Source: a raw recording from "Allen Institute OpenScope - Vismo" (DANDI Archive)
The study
Awake head-fixed mice on a running wheel watch moving random dots while a multiplane two-photon microscope records V1 and higher visual areas, to study how cortical cell types and areas process visual motion and figure-ground interactions.

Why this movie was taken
It is one excerpt of many, not selected for its content, and may be uneventful. Male Pvalb-Cre;Ai162 mouse 731327, aged 153 days; GCaMP6s in parvalbumin (PV) inhibitory interneurons brightens as calcium rises after firing. Left: V1, 257 µm deep; right: anterolateral area AL, 153 µm deep; recorded together, 2 of 8 planes, chosen for visible cell bodies. The clip has 158 frames over 0-49.69 s, about 0.32 s apart, each averaging 3 raw frames, so fast changes are blurred. Pixels 0.936 µm; motion-corrected, 1 px smoothing, no bleaching correction stated; fixed contrast set separately per panel, gamma 0.75; may be rotated or mirrored. No dots until 6.8 s, then 1 s of dots every 1.5 s (last onset 48.8 s): circular patch, background or both, varying in direction and density (1, 6 or 9), coherence 100%. Recorded running speed is 0 throughout.

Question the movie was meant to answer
Does PV-cell fluorescence in V1 and AL change, if at all, with dot onset or with the kind of dot stimulus, and in which cells?

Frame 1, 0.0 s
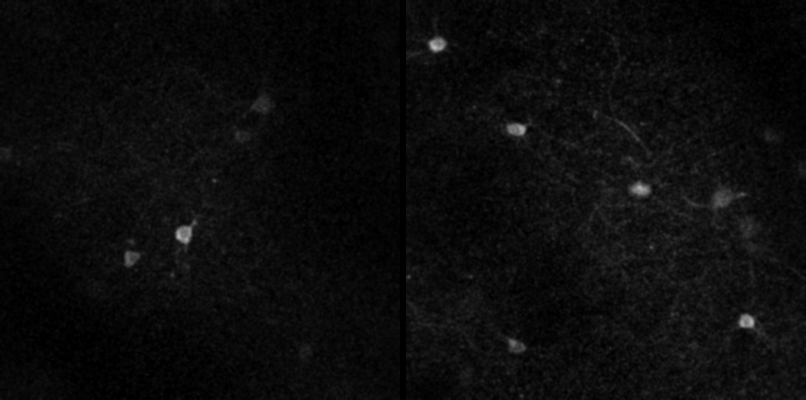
Parvalbumin (PV) interneurons in two connected visual areas, V1 and AL, are carrying GCaMP6s here, a small, scattered minority among excitatory neurons that are unlabelled and so invisible. In mouse cortex generally, PV cells are mostly fast-spiking basket cells: they pool input from thalamus and many nearby pyramidal cells, then release GABA around pyramidal somata and proximal dendrites, setting gain and spike timing. Because they sample so broadly, they are often weakly tuned, so moving dots might drive many together. Size could act either way: in mouse V1, PV cells respond more strongly to small gratings centred on their receptive fields than to large ones [PMC5946730], but a patch outside those fields would leave only the background to drive them. Calcium entering with spikes brightens the sensor, but GCaMP6s decays slowly and PV cells buffer calcium strongly, so single spikes will blur into slow rises.

No dots have appeared yet and the mouse is still, so this is ongoing activity without motion stimulation. In V1 one soma with a short process stands out, beside a dimmer angular neighbour and two faint somata farther off; the bright cell's rim slightly outshines its centre, as expected for a sensor kept out of the nucleus. AL shows several bright somata and thin dendrites or axons threading the neuropil. One frame cannot separate firing from expression or focal depth, and separate contrast settings prevent comparing areas by brightness.

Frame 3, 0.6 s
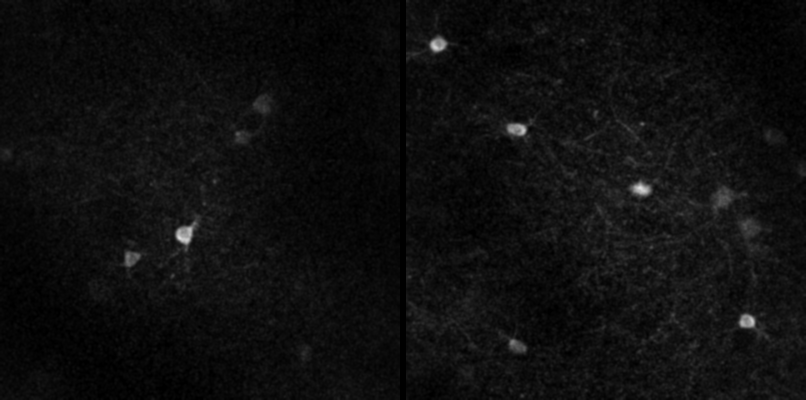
PV cells in both areas may be firing a little more together over this half second. The main V1 soma and the central AL soma each gain nearly half their fluorescence by 0.6 s, the angular V1 cell and the central AL cell's upper-left neighbour gain about 30%, and the other bright AL somata 15-20%. The neuropil lifts too, by about a third in V1 and a quarter in AL, and the main V1 cell's fine branches become easier to see. A rise shared by somata and neurites of two areas suits a common increase in input, and with no dots on screen and the mouse still, it would have to be internal, perhaps an arousal or network fluctuation.

A shift in depth also contributes. In AL, part of the long curved neurite above the central soma fades and the process of the dim cell to its side drops out, while other thin neurites come into view. Calcium does not swap one set of branches for another like this, so the tissue probably moved slightly along the optical axis. Movement alone would not be expected to brighten almost every cell in both planes at once, but half a second is too short to decide how much of the rise is firing.

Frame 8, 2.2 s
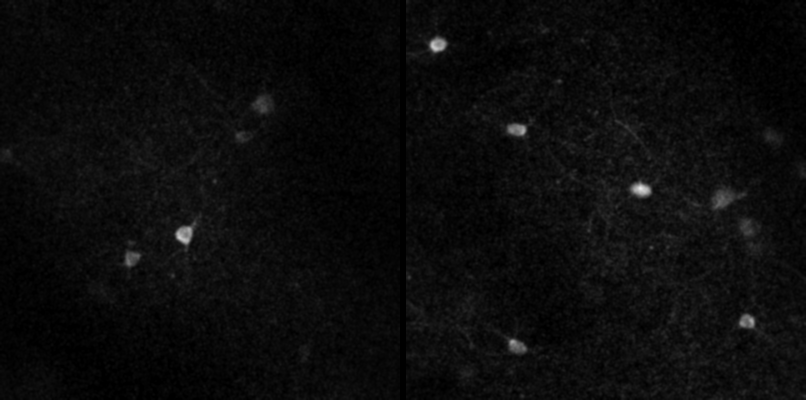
The small shared rise in PV-cell calcium is now subsiding, unevenly. By 2.2 s the neuropil has lost about a quarter of its 0.6 s level in both areas, the main V1 soma about 15%, and the lower-right AL soma and the central cell's upper-left neighbour 20-30%, while the central AL soma keeps brightening until 1.9 s. A fall over 1-2 s is a plausible speed for GCaMP6s clearing after modest firing.

The lower-left AL cell goes its own way: its soma brightens by more than half, and its long dendrites appear together near 1.6 s, then mostly fade by 2.2 s although the soma stays brighter than at the start. Back-propagating spikes could load soma and dendrites together, but GCaMP6s would probably not clear from the dendrites so quickly. Thin branches near the central soma also come and go, and in V1 a faint spot emerges just above the angular cell, so slow movement through focus is probably mixed with real activity. Because no dots have appeared, this sets the size of non-visual fluctuation that any later response must exceed.

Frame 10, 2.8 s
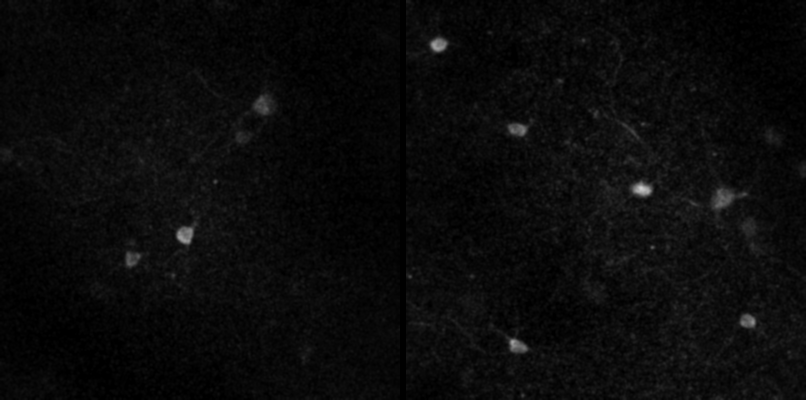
PV-cell fluorescence in both areas drops together here, to the lowest level so far in several cells. Between 2.2 and 2.8 s the main V1 soma, the uppermost AL soma and the central cell's upper-left neighbour each lose more than a quarter of their brightness, and the angular V1 cell and the lower-right and central AL somata 14-20%. Calcium clearing after the earlier rise probably accounts for part of this shared loss.

The tissue is also moving through focus. In V1 the larger faint soma brightens by about a quarter while the others dim, and in AL the dim cell beside the central soma becomes clearer while the soft soma below it fades; neighbours moving in opposite directions fit depth better than inhibition. The nucleus helps show it: in the main V1 cell and in two AL cells the dark centre seen at 2.2 s partly fills in as the rim dims. Because cytosolic GCaMP6s is largely kept out of the nucleus, the plane has probably slid from mid-soma toward a cap of cytoplasm. The two causes cannot be separated cell by cell in 0.6 s.

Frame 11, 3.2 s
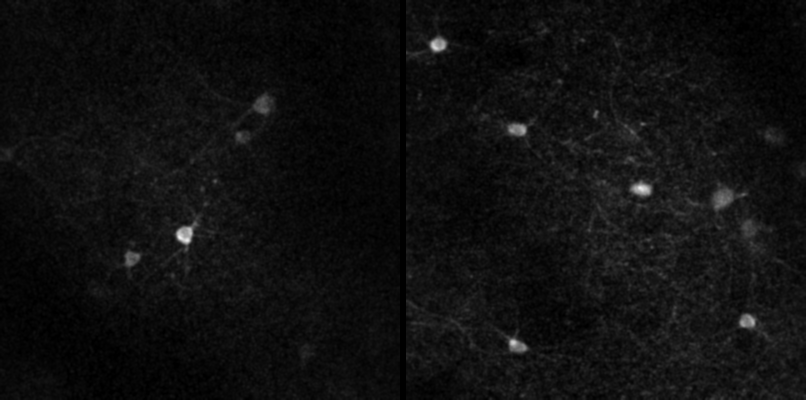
PV cells in both areas are probably firing together, the clearest shared event so far. Within one frame the main V1 soma gains about two thirds, the angular cell nearly 40%, and in AL the central cell's upper-left neighbour, the lower-right cell and the uppermost cell gain 40-55%, with a smaller rise in the central soma. Fine processes light up across the AL neuropil, which brightens by about three quarters, while in V1 thin dendrites appear around the main cell and a long process emerges near the two faint somata.

Gains this widespread, with hardly any cell dimming, differ from the earlier mixture of gains and losses, so focus alone is a poor explanation. With no dots on screen and the mouse still, the drive would be spontaneous, perhaps a cortical or arousal-related fluctuation reaching V1 and AL at once. Because PV cells follow the mean activity of nearby pyramidal cells in mouse V1 [PMC5946730], unlabelled excitatory cells probably became more active too.

Movement still contributes: part of AL's curved neurite blurs, and a darker nucleus returns in the main V1 cell. If firing dominates, the raised level should outlast this frame and fade gradually.

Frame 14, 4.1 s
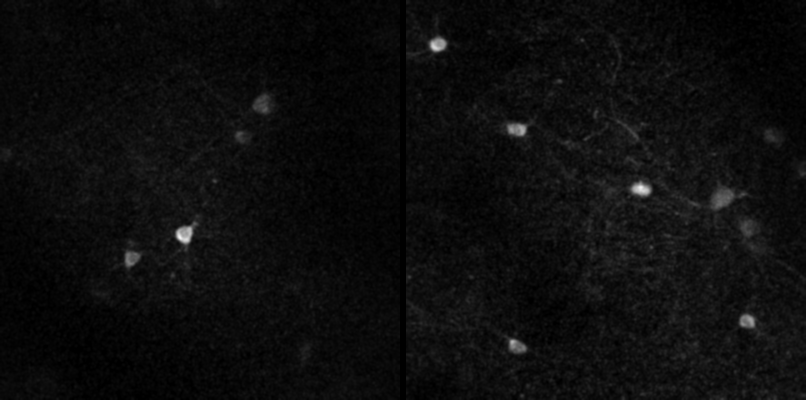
The PV somata keep the calcium they gained at 3.2 s while the neuropil begins to lose it. The main V1 soma rises a little further to 3.8 s before easing at 4.1 s, the angular cell stays up, and in AL the central, upper-left and uppermost somata hold at or above their 3.2 s level. The neuropil stays bright at 3.5 s, then falls by about a fifth in both areas by 4.1 s. Somata holding while thin processes fade suits a modest burst: small neurites have more membrane for their volume and clear calcium sooner than a strongly buffered soma, where GCaMP6s also decays slowly. This persistence supports shared spontaneous firing at 3.2 s.

Individual neurites still show movement through focus. A long process below the dim AL cell is clear only at 3.5 s, and the lower-left cell's dendrites largely disappear by 3.8 s as its soma starts to dim. By 4.1 s the curved neurite has returned and a different process is visible between the central and dim cells, so single branches remain poor evidence of firing.

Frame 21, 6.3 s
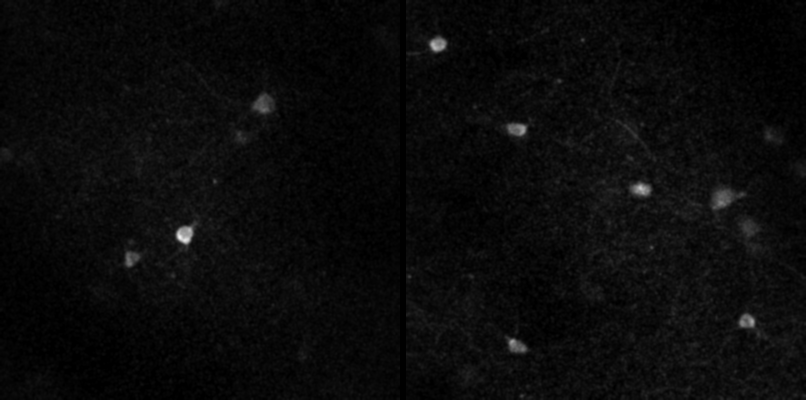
PV cells in both areas probably fire less and clear calcium together before the first dots. After a second small lift at 4.4-4.7 s, AL neuropil falls by about 40% over 1.5-2 s. The somata fall with it: by 6.3 s the central, upper-left, uppermost, lower-left and lower-right AL somata have all lost roughly a quarter to a third. In V1 the main cell peaks later, at 5.4 s, then loses about a fifth, and the angular cell and the smaller faint soma dim too.

This slow decline, shared by somata and neurites of two areas, looks more like GCaMP6s clearing after modest activity than the earlier swapping of branches. The curved neurite stays traceable as the fine mesh around it disappears, so the focal plane has not moved far. The exceptions are the larger faint V1 soma, which holds its brightness, and AL's dim cell, which loses only about a tenth; both could be out-of-focus cells held up by a little residual depth drift. With the mouse still and no dots on screen, the drive that is being withdrawn was internal, perhaps an arousal or network fluctuation.

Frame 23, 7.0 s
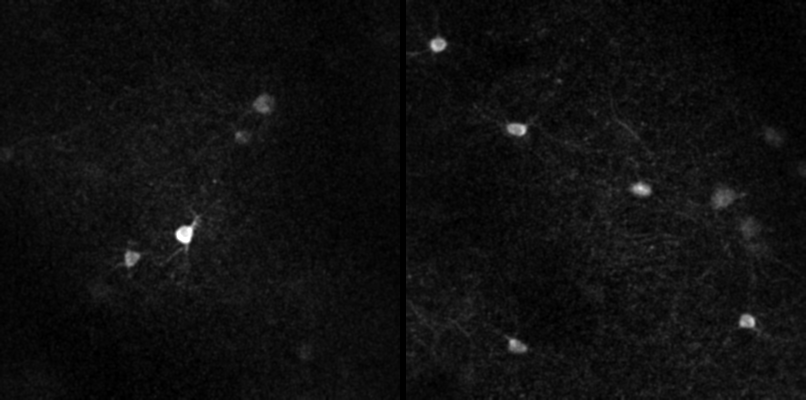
PV cells in both areas brighten together as the first dots appear, a strong candidate for a visual response. These are dense background dots filling the surround, and by the frame at 7.0 s the main V1 soma has gained about half over its 6.3 s level, the angular cell about three quarters, and AL's lower-right cell and the central cell's upper-left neighbour about half, with smaller gains in the central and uppermost somata. The neuropil rises by more than half in V1 and by half in AL, and the main cell's upper process and lower branches light up with its soma, as expected if spikes load soma and proximal dendrites together.

A single onset cannot establish visual drive. A similar shared rise occurred at 3.2 s without dots, and fluorescence had already edged up at 6.6 s; since each frame averages about 0.3 s, that one may or may not include the first dots. Depth shift also contributes: the smaller faint V1 soma sharpens while AL's dim cell weakens and its curved neurite fades. Further somatic brightening, and the same rise at later onsets, would favour a response to the dots.

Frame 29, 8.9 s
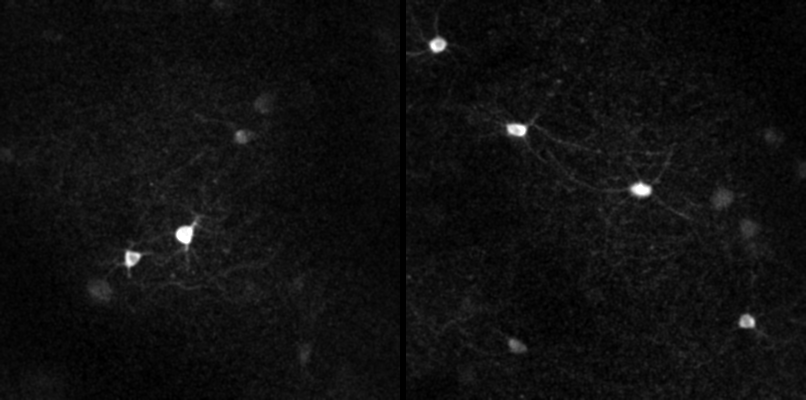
Most in-focus PV cells in both areas go on gaining calcium through the first two dot periods. By 8.9 s the angular V1 soma has nearly doubled since 7.0 s, the central AL soma has nearly doubled, and its upper-left and uppermost neighbours are brighter by more than half; the main V1 cell climbs less, perhaps because it is close to display saturation. Dendrites of the central AL cell and its upper-left neighbour become traceable until they meet or overlap in projection. Slow GCaMP6s could sum across the dots at 6.8 and 8.3 s, and the neuropil supports this: in both areas it sags slightly after the first dots end and lifts again at 8.5 s, with a step in the angular and uppermost somata.

The tissue also slides through focus, mostly one way. The larger faint V1 soma loses more than half its brightness as a soft soma emerges beyond the angular cell and long wavy neurites appear below the main cell, while AL's dim and lower-left somata weaken. This movement could inflate the angular cell's rise, which accompanies the emergence of its soft neighbour. The shared gain in both areas still fits raised firing.

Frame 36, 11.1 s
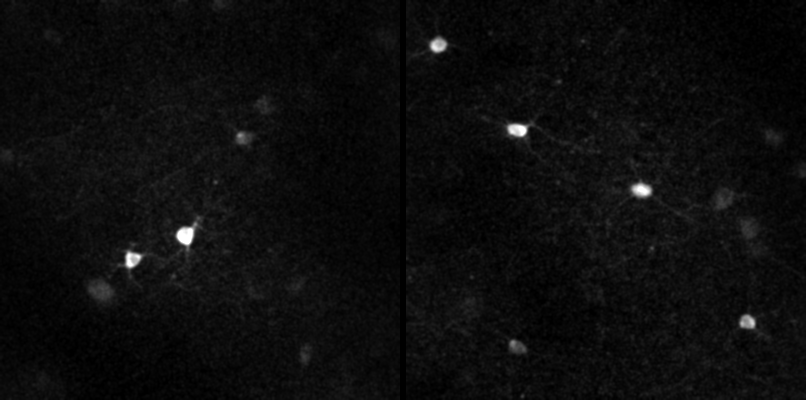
PV cells in both areas lose part of their calcium in the gap after the second dots and regain it with the third. After 9.2 s the AL neuropil falls by about a fifth by 9.5 s, and by 9.8-10.1 s the V1 neuropil and the smaller faint V1 soma are down by about a quarter, the central and uppermost AL somata by nearly a fifth, and the main and angular V1 cells by 5-7%. With dense dots on from 9.8 s, the main cell has recovered by 10.4 s, the angular and smaller faint somata peak near 10.8 s, and the upper-left, uppermost and lower-right AL somata brighten again. The neuropil weakens once more at 11.1 s, after the dots end.

A dip and recovery shared by so many somata, at the rhythm of the dots, makes visual drive more likely than at the first onset. Its size is still within the fluctuations seen before any dots.

Fast fading of single branches again points partly to movement: V1's long wavy neurites largely vanish by 10.1 s and do not fully return, while a different short branch appears beside the main cell's upper process at 10.8 s.

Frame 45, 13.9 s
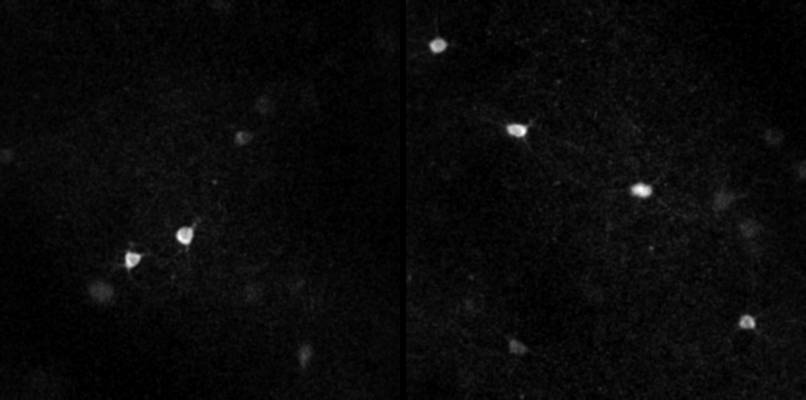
PV cells in both areas respond differently to two successive patterns: a rise with the dense patch and background, then a shared loss of calcium around a sparse patch shown alone. With the 11.3 s dots the V1 neuropil lifts by about a fifth, and in AL the upper-left and uppermost cells brighten by 10-15% while the lower-right cell rises by more than 40% to a peak at 12.3 s, too large and too long for noise.

From then on almost everything declines. By 13.9 s the neuropil has fallen by nearly half in V1 and a third in AL, the main V1 soma by about 30% from 11.4 s with a darker nucleus inside a bright rim, the angular cell by about a fifth, the upper-left and uppermost AL somata by roughly 30%, and the lower-right by nearly half. The sparse patch at 12.8 s does not interrupt this. It may have driven too little of these cells' visual field, or missed their receptive fields, leaving GCaMP6s to decay; a coincident fall in internal drive would look the same. Depth drift adds to it, since dendrites near AL's upper-left neighbour stand out at 12.0-12.7 s, then others near the central cell.

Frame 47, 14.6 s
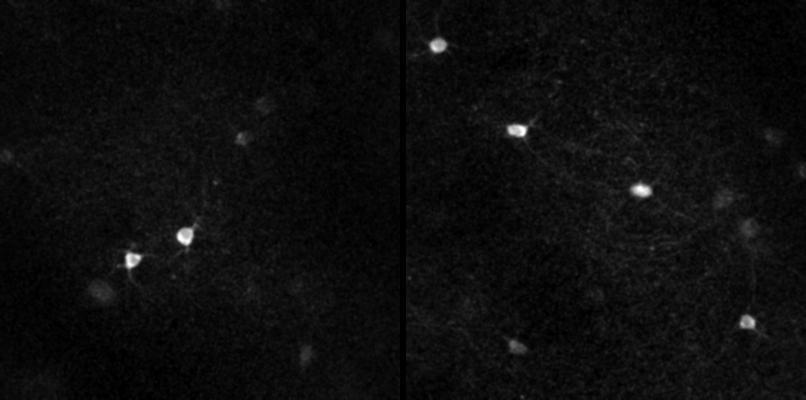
PV cells in both areas gain calcium together, a clear candidate response to dense background dots. Little has changed at 14.2 s, but at 14.6 s, with the 14.3 s dots on, the neuropil brightens by about 40% in each area, fine curved neurites light up around the central AL soma, and the angular V1 cell's processes become traceable. The somata join in: the central AL cell gains nearly a fifth, the other bright AL cells about 15-25%, and the V1 main and angular cells 10-15%. Retinal drive could reach both areas this quickly, and thin processes should show the largest relative change because strongly buffered somata lag.

The contrast with the falling signal during the preceding sparse patch suggests that the kind of stimulus matters. A step of this kind also occurred at 3.2 s with no dots, so coincidence is possible for one onset. Focus adds detail: the main V1 cell's nucleus has filled in, and AL's dim cell loses its side process while a different one appears between the soft soma below it and the lower-right cell. A rise that outlasts this frame would favour firing.

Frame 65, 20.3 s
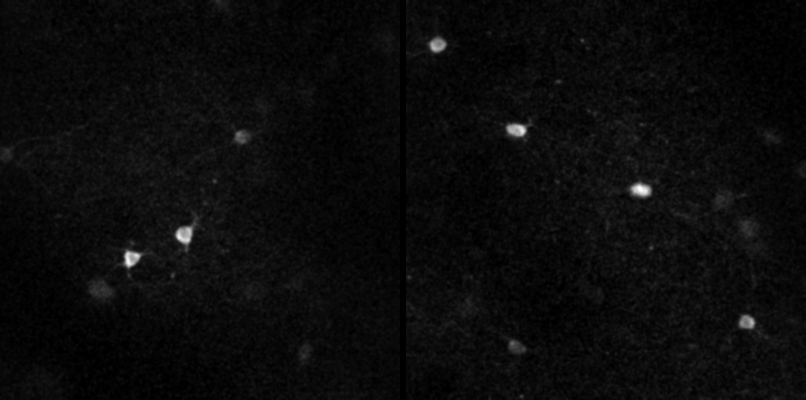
PV-cell calcium now rises and falls roughly with the dots rather than staying raised. The V1 neuropil climbs until 15.2 s, drops by about a quarter at the end of that dot period, rises only weakly with the mixed patch and background at 15.8 s, then peaks near 18.0 and 19.6 s during the background dots that began at 17.3 and 18.8 s, sinking by about 30% in each gap. AL neuropil follows a similar course, though it is less regular.

The somata take part. The main V1 cell dims to 15.8 s, brightens to 17.7 s, dims to 18.7 s and brightens again by 19.3 s, swings of about a quarter. The smaller faint V1 soma and AL's central cell repeat the last two cycles. Such repetition is hard to get from slow drift and fits visual drive through slow GCaMP6s, with full-field motion probably engaging more of the inputs these cells pool. No cell builds up calcium across repeats, because the gaps allow much of it to clear.

Focus still selects which branches appear: by 20.3 s the main cell's fine branches have faded while a long process near the far faint soma becomes clear.

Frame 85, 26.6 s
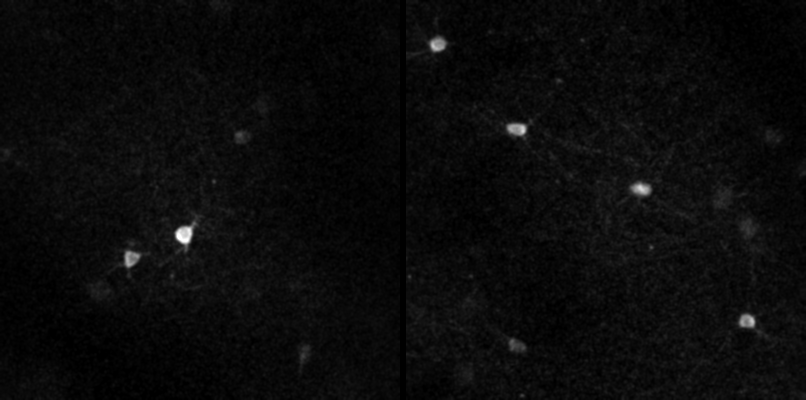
PV cells in the two areas first respond together, then separately. With the patch and background at 20.3 s, the main V1 soma gains nearly 40%, AL's central cell about a fifth, and its upper-left and uppermost neighbours more than 40%, with dendrites between the AL cells standing out at 21.2 s. A lone patch at 21.8 s brings no shared rise: all three AL somata and the angular V1 cell lose calcium to 22.8 s.

Sparse background dots at 23.3 s then lift AL, where neuropil rises by more than a third and the lower-right soma by over a quarter, while V1 neuropil stays flat and the angular cell keeps dimming. The patch at 24.8 s does the reverse. The main V1 cell, which had flickered up at 24.4 s but returned by 25.0 s, gains about a third by 25.6 s as dendrites radiate from its bright soma, so these dots could have started that rise. AL neuropil and the central soma instead fall to a low at 25.0-25.3 s before recovering.

Opposite changes in the two areas suggest separate drive, perhaps different receptive fields or motion preferences, though drift contributes as the soft soma beyond the angular cell fades.

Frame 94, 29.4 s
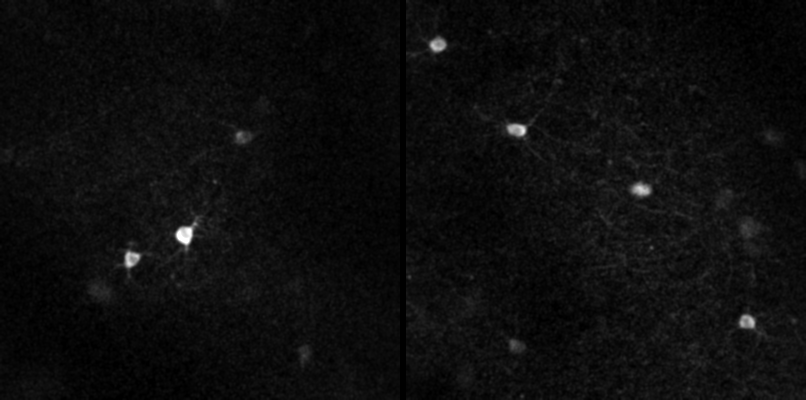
AL's PV cells begin a shared rise at 29.4 s that could be a response to the dots that have just come on. The neuropil brightens sharply within one frame, with a fine mesh below the central soma, and somata join: the lower-right and uppermost cells gain about a fifth, the upper-left about a tenth, and the lower-left about half of a dim level. The patch and background appeared at 29.3 s, and this frame averages about 0.3 s, so it may hold enough time for visual input to reach AL and start the sensor. A spontaneous burst or a shift in focus remains possible; somata that go on brightening would favour firing.

Before this, AL drifts down from 27.2 s and the sparse patch at 27.8 s does not interrupt it. V1 does change: by 28.8 s the angular cell has gained about a quarter, the smaller faint soma about half and the main cell about 15%, with a curved process becoming clear near that faint soma. This comes about a second after onset, slow for a visual response but possible for GCaMP6s, and the emerging process shows that depth also contributes.

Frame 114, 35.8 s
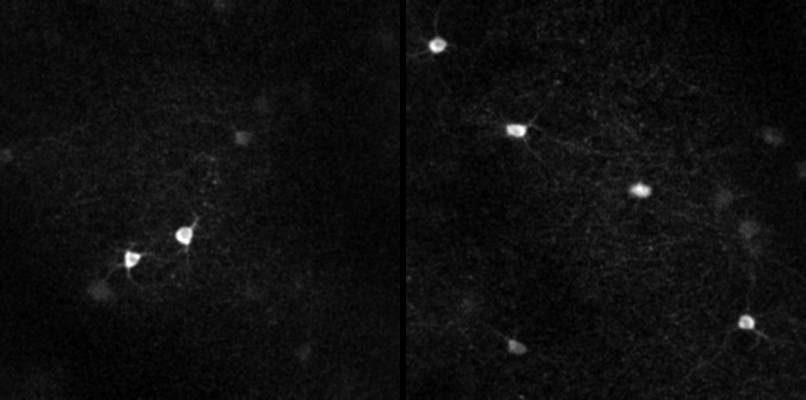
AL's PV cells complete a real shared rise, and V1's then respond to a different pattern. By 30.1 s the uppermost and lower-right AL somata are more than 50% brighter than at 29.1 s, the upper-left nearly 50% and the central about a third; they ease with the neuropil by 30.7 s as that dot period ends. Somata that keep gaining for two more frames support firing at 29.4 s over a branch swap.

The dense patch and background at 32.3 s lift V1. The angular cell, which had only fluctuated before, jumps by about 30% in one frame and stays up to 33.5 s; the neuropil rises by half, and the smaller faint and soft somata brighten. The main cell gains less than a tenth, near display saturation, then loses over a quarter by 33.5 s, so the neighbours soon part. The same kind of stimulus at 35.3 s again lifts V1 neuropil and the angular and smaller faint somata by 35.8 s. The central AL cell peaks near 33.2 s but does not brighten at 35.8 s.

Drift continues, as AL's lower-left soma sharpens and gains a process, but V1's repetition with one dense pattern is better explained by visual drive.

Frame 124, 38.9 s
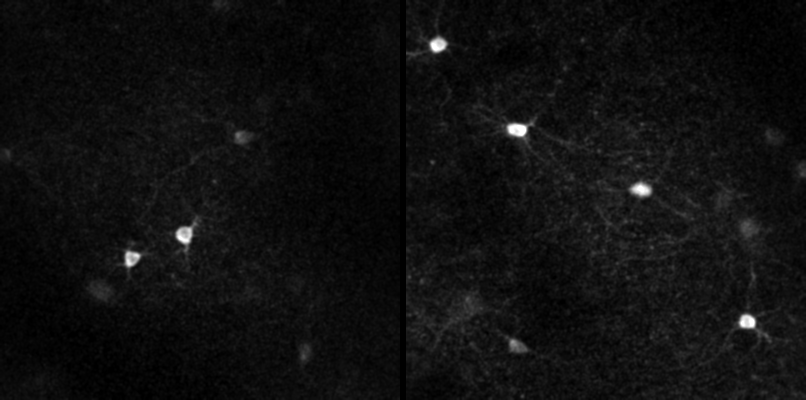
V1's PV cells peak first here, then AL's rise together without much help from V1. The V1 response to the dense dots at 35.3 s tops out at 36.1-36.4 s: the angular cell reaches its brightest level yet, and the smaller faint and soft somata and the neuropil peak with it, before all decline. Sparse background dots at 36.8 s bring no V1 rebound; the angular cell dims through 38.0 s until its nucleus shows, as slow GCaMP6s clears.

After the sparse background dots at 38.3 s, AL brightens strongly. By 38.9 s the upper-left soma gains nearly 40% over 38.0 s, the central and lower-right about 30% and the uppermost nearly 20%, the neuropil rises by more than half, and dendrites light up around the cells. V1 neuropil rises only slightly and its main cell by about 15%, while the angular cell goes on fading. AL also rose more than V1 at 23.3 and 29.3 s, and all three patterns shared a background moving in the same direction, so these AL cells or their inputs may prefer it. A burst confined to AL remains possible.

Focus still drifts, as V1's upper faint soma fades and AL's lower-right nucleus fills in.

